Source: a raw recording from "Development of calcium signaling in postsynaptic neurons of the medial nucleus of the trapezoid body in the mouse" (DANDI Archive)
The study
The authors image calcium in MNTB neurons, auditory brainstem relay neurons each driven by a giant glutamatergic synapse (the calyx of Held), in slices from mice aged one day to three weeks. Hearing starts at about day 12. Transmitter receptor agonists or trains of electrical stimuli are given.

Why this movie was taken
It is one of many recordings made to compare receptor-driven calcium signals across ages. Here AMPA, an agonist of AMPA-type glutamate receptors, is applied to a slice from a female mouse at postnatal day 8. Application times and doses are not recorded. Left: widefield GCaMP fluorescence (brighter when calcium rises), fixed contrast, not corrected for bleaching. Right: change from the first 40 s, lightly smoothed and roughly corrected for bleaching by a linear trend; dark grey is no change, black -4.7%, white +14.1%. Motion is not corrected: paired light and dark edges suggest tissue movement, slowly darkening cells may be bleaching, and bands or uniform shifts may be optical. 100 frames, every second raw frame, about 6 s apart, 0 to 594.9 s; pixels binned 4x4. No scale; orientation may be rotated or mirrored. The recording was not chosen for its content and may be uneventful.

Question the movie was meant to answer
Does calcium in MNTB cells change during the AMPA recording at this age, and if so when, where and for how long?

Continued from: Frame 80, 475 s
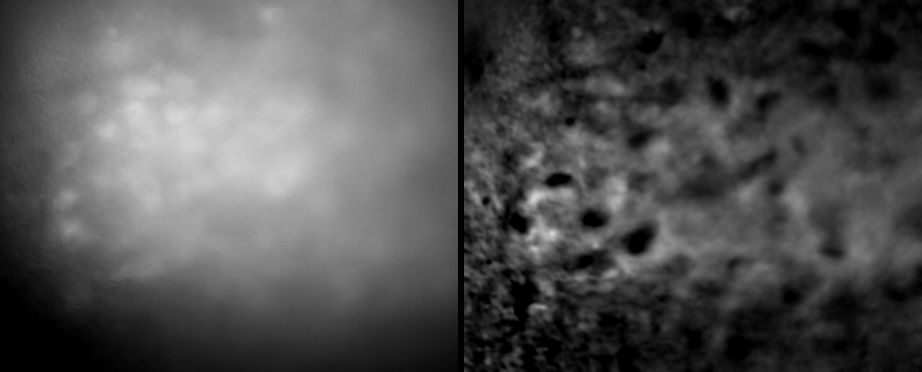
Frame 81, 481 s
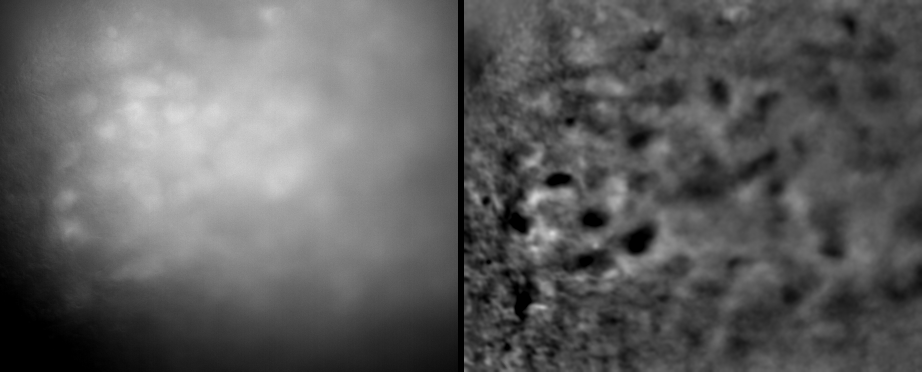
The MNTB neurons remain quiet from 475 to 481 s. No soma gains or loses contrast against its immediate neighbours, so there is no sign of AMPA-driven calcium entry restarting or of a cell releasing a leftover load. The weak trace of the deep pair, the patch among the darkened somata and the dark somata themselves all keep their outlines.

The upper and lower edges recover within these 6 s, while the cell-rich middle changes little. Labelled cells and sparsely labelled tissue brighten together there, which confirms that the darkening at 475 s was optical and not a fall in calcium. With the edges level again, the central tissue stands only about 1% above the lower edge, a small fraction of the contrast at the peak of the response. Net entry is probably small by now, although a bleaching correction tied to the end of the recording could hide a lasting, uniform residue.

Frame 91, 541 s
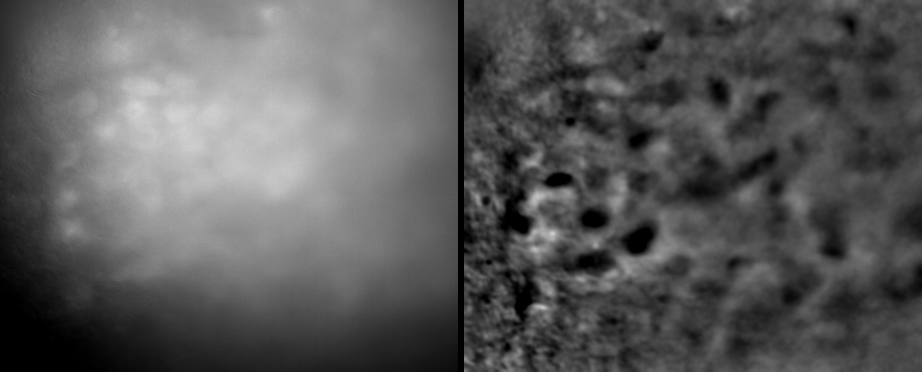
The MNTB neurons stay quiet from 481 to 541 s, with no soma stepping up or fluctuating on its own. If AMPA remains in the bath, it drives no new net calcium entry large enough for GCaMP to report, and slow sampling would miss brief transients.

The only trend is slow: the map dims slightly, and several already dark somata, most clearly the one at the lower edge of the dark cluster, deepen a little. A minute-long creep without any step fits brightly labelled cells bleaching faster than the linear correction allows, or continued slight movement of the slice margin, better than active extrusion pushing calcium below rest, though a small fall cannot be excluded. The darkest somata are at the limit of the map and could not show a further fall.

The patch among the dark somata keeps its shape and loses only a little contrast. Having outlasted the decline of every other site, it is better explained by displacement or focus change than by calcium awaiting clearance.

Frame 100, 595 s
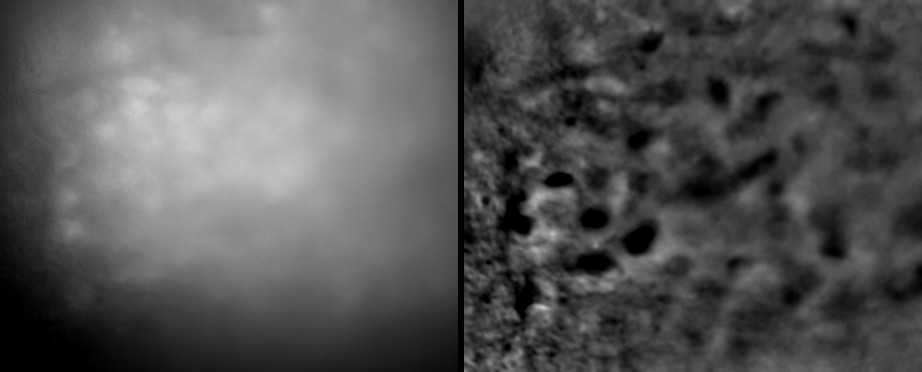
The MNTB neurons end the recording without new events. From 541 to 595 s no soma steps up or fluctuates, so there is no sign of renewed AMPA-driven calcium entry. The dark somata deepen a little further as the map sinks slowly toward zero, most clearly the one at the lower edge of the cluster. This creep fits bleaching beyond the linear correction or slight movement better than calcium falling below rest. The edge darkening at 547 s is optical.

Over the whole movie, the system gives one shared calcium response. Fluorescence rises across the field from about 150 s, is half up by about 166 s, peaks near 7.5% at 198 to 210 s, loses half of that by about 290 s and then tails off over minutes. Individual neurons add to it with their own timing, the clearest by a step at 174 s. Steady AMPA depolarization, then desensitization or washout with clearance catching up, would explain this. The matching start in other recordings of this set, at about 144 to 156 s, makes AMPA the probable trigger even without a stored application time. The superficial somata never rise beyond the haze around them.

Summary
MNTB principal neurons are relay cells that the calyx of Held drives through somatic AMPA receptors. Depolarization lets calcium in, and pumps, exchangers and stores clear it; GCaMP reports the balance. These P8 cells stay near rest until about 144 s, apart from four soma-sized patches that brighten by up to 2 to 3% from about 30 to 48 s, some probably through drift. Then the whole field rises together. Fluorescence lifts from about 150 s, becomes cell-patterned by 168 s, reaches half its rise at about 166 s and peaks near 7.5% at 198 to 210 s, with the strongest sites at 12 to 14%. One central neuron steps up on top of this at 174 s, and the lower central tissue peaks last, at about 228 s. Half the rise is gone by about 290 s and roughly a third remains at 355 s, fading over minutes. AMPA washing in, holding many cells depolarized and then losing effect through desensitization or washout, probably explains this. The superficial somata brighten only with the haze around them and later fade, more likely through bleaching and displacement than falling calcium.

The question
Yes, very probably. Calcium rises across the imaged MNTB from about 150 s, peaks at 198 to 210 s and declines slowly, with half lost about 90 s after the peak. It is most intense in the central and lower central cell-rich tissue, and nearly the whole labelled area takes part. The application time is not stored, but fluorescence starts to rise at about the same time in AMPA recordings from another P8 mouse and when NMDA is given to tissue from this one, so agonist arrival is the likely cause. Widefield haze mixes cells, no vehicle control was available, and optical dips lasting a frame or two (for example at 174, 264, 379 and 475 s) interrupt the traces. When, or whether, calcium fully returns to rest cannot be told, because the bleaching correction ties most regions to near zero at the end.

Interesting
First, the response is shared but not simultaneous: half-rise times spread over about 20 s across the tissue, and peaks run from about 190 s in the upper deep tissue to 228 s in the lower centre. Agonist may reach some regions first, or cells may differ in AMPA receptors and clearance. Confidence is moderate, since light changes at the edges blur the timing; a co-perfused dye to time arrival, and cyclothiazide to block desensitization, would help separate these.

Second, one central neuron nearly doubles its brightness above nearby tissue within about 6 s at 174 s, and keeps almost all of that gain for a minute or more, with a short extension that is probably a process. Crossing a spike or calcium-channel threshold during the ramp could explain this. I am confident of the rise and unsure of its cause. Faster imaging with patch recording, with and without tetrodotoxin or calcium-channel blockers, would test it.

Third, the sharpest superficial somata gain nothing over their surroundings while deeper cells respond, and the slice margin begins to shift several times faster just as the response starts. Surface cells may be damaged, or already calcium-loaded so that GCaMP has little range left; cells may swell as AMPA admits ions, or the bath change may push the tissue. Confidence is low. In the MNTB at P8 to P12, glutamate also raises calcium in oligodendrocytes through AMPA receptors [PMC6771819], so not all AMPA-driven change need be neuronal. A calcium-insensitive red marker, z-stacks, a viability dye and a vehicle control would discriminate.

